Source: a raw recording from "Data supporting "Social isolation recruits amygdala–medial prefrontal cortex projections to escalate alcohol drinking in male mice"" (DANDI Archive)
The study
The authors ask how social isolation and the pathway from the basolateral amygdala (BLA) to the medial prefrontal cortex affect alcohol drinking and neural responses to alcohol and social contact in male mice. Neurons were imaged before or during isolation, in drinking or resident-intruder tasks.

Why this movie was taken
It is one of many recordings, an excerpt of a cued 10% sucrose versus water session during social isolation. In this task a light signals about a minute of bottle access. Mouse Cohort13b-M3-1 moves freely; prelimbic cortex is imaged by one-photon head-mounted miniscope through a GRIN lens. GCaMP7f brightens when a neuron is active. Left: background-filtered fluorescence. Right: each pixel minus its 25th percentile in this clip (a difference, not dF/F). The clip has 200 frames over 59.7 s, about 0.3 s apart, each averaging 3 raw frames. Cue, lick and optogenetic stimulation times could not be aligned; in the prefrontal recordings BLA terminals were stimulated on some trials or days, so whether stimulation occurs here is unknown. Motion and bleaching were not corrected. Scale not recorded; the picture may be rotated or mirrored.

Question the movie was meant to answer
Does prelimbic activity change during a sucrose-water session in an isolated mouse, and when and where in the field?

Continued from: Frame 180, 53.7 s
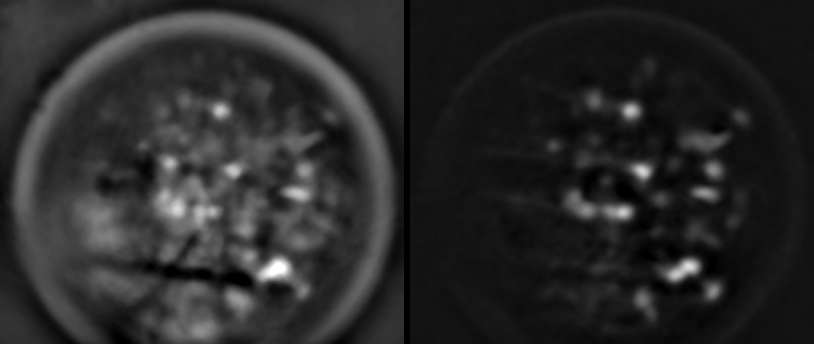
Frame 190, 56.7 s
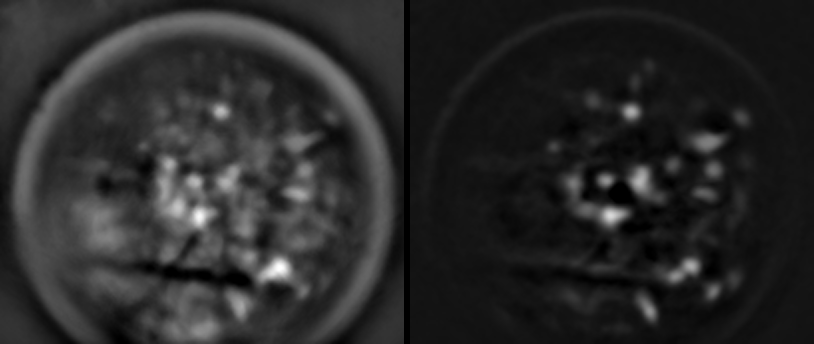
Prelimbic activity draws inward, as neurons around the centre are recruited in turn while the pair beside the vessel keeps quietening. Both partners dim together through 56.7 s, continuing the slow fade that follows their surge. In the signal between the original cluster and the centre, the dimmer lobe overtakes the former core by about 55.2 s and strengthens to 56.7 s, supporting two adjoining cells and a local handoff.

Within the adjacent dark area, a compact neuron emerges from 54.3 s and builds to about 56.1 s, so that area holds a cell able to fire. The dark spot beside it is still probably filter undershoot. The dominant central neuron fades until about 55.8 s, then a signal joins on its vessel side and intensifies by 56.7 s, probably a neighbour. Vessel lines and the lens rim reappear then, so some of that late gain may be movement.

A flank site and the cell across the vessel strengthen earlier, before that movement. These staggered, opposing changes fit shifting excitation and local inhibition, not a field-wide drive.

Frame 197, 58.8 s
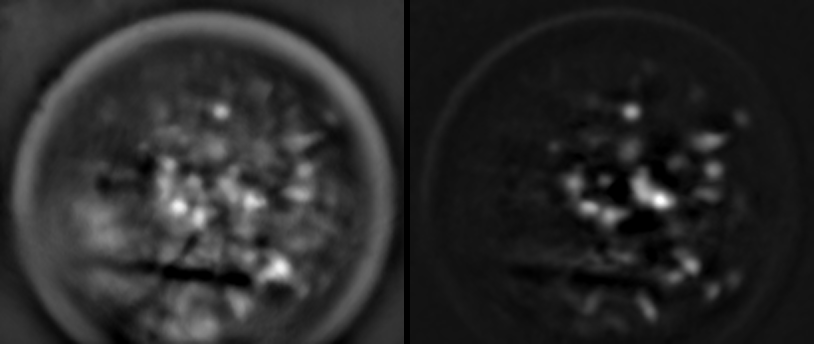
Prelimbic activity stays near the centre but passes between adjoining neurons there. The elongated central signal peaks near 57.0-57.3 s, then dims modestly as a compact cell at its vessel-facing end strengthens by 57.6 s, rises steeply to 58.2 s and becomes the strongest site, holding through 58.8 s. The tissue shifts most near 57.0 s and stays slightly displaced, but that gain keeps growing after the shift and appears as a distinct spot in the filtered view, so a second neuron starting to fire is likelier than movement or a process filling.

Toward the original cluster, the leading lobe fades while a neighbour on its cluster side brightens from about 58.2 s and overtakes it by 58.8 s. The former core, on the opposite side, keeps fading, so activity passes on to another cell rather than back. The small neuron beside the dark spot also wanes, and a diffuse site away from the vessel emerges, perhaps a deeper cell.

The brighter partner beside the vessel dims further. The dark patch deepening beside the new central site is probably filter undershoot. Shifting excitation and local inhibition again fit better than a field-wide drive, with no cue, lick or stimulation assignable.

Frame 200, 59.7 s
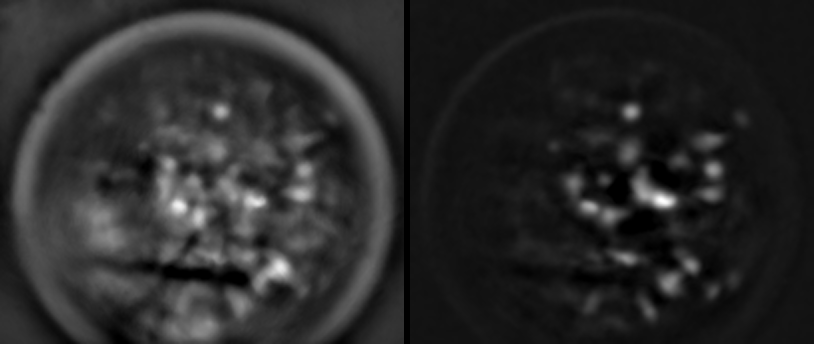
Prelimbic activity extends back toward the vessel as the clip ends, while the compact central neuron stays bright. Its signal remains the strongest and broadens away from the original cluster by 59.4-59.7 s; an adjoining cell or a slight shift could explain this. The elongated signal beside it eases, so the two still look like separate neurons.

Beside the vessel, a spot just past the dimmer partner of the pair brightens steadily from 59.1 s and about matches the brighter partner, while the dimmer partner itself barely changes. A third neuron at the vessel's end is therefore likelier than renewed firing in the partner. A thin site along the vessel also builds. Both gains appear in the filtered view, but the vessel's dark trace fades in the difference view at the same time, so movement may contribute to both. Toward the original cluster, little changes.

Across the clip, prelimbic activity changed mainly by staggered turnover among cells, with one broad recruitment from about 30 to 32 s and no surge that engaged most sites. Background filtering would hide a uniform brightening of the field. Whether sucrose, water or BLA stimulation drove any of it cannot be determined here.

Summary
Prelimbic pyramidal neurons receive BLA excitation, and the same axons recruit local inhibition [PMC4804386]. GCaMP7f reports the calcium rises that follow firing. In this clip, prelimbic activity moved among small, changing groups of neurons. A central cluster led at 0 s, then faded over about 4 s as scattered cells joined. Cells near the vessel led around 10-13 s and an outer-flank group around 15-17 s. By 22.2 s, activity was spread among widely separated sites.

The far-flank neuron surged twice: it climbed in steps from about 24 to 31.8 s, faded until 38-39 s, climbed again to about 42.5 s and then waned. The sharpest recruitment came at 30.0-31.8 s, when clearly bright sites roughly doubled from 13 to 27; more joined near 43-44 s. A pair at the vessel's end surged by 51.6 s, before central neighbours dominated through 59.7 s. Signals fell by half in a median of about 4.4 s, against roughly 0.1 s for GCaMP7f after visual stimuli in mouse visual cortex [PMC10060165]. Two comparison recordings faded as slowly, so a slow fade does not by itself show tapered firing; climbs lasting seconds do suggest repeated firing. Staggered gains and losses fit shifting excitation, adaptation and local inhibition, though none was measured directly.

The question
The movie answers this partly. Prelimbic activity changed throughout the session excerpt, mainly as which neurons were active. The frames at 0.0, 22.2, 33.0, 49.2 and 59.7 s show this: a central cluster, separated sites, a broad multi-site pattern, wider recruitment around the vessel, then central dominance. The step near 30 s exceeds what independently timed cells usually give, but it is one event, and many sites took no part. The background filter would hide uniform brightening, so a diffuse field-wide change cannot be excluded. Compact spots in the filtered view support the main calcium rises; faint streaks and weak edge changes may be movement, which was largest near 57 s.

The movie cannot show whether cue, sucrose, water, licking or BLA stimulation caused any change. One mouse and no group-housed comparison also leave isolation's effect untested.

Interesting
1. Three different touching pairs lie beside the vessel. The pairs near 12 s and 33 s split or alternated, whereas the one near 51 s surged together after its cells started about 3 s apart. Close neighbours therefore need not share drive, but some may intermittently. Confidence is high that the pairs are distinct, moderate for shared input, because scattered light inflates synchrony. Two-photon imaging with event times would test this.

2. The far-flank neuron and the broad site near the original cluster, far apart in the field, rose together from about 39 s, peaked near 42.5 s and declined together. They could share an input, or coincide once, since the flank neuron's earlier surge had no such partner. Confidence is high for the matched timing, low for its cause. Aligning both traces to licks, locomotion and stimulation across many trials would separate these.

3. Adjoining cells repeatedly exchanged activity, as near 8, 12 and 55-59 s. This could reflect lateral inhibition, or independent fluctuations. Confidence is low to moderate, since overlapping cells, slow decay and filter undershoot can mimic exchange. Motion-corrected source extraction, shuffled-trace comparisons and interneuron silencing would test it.

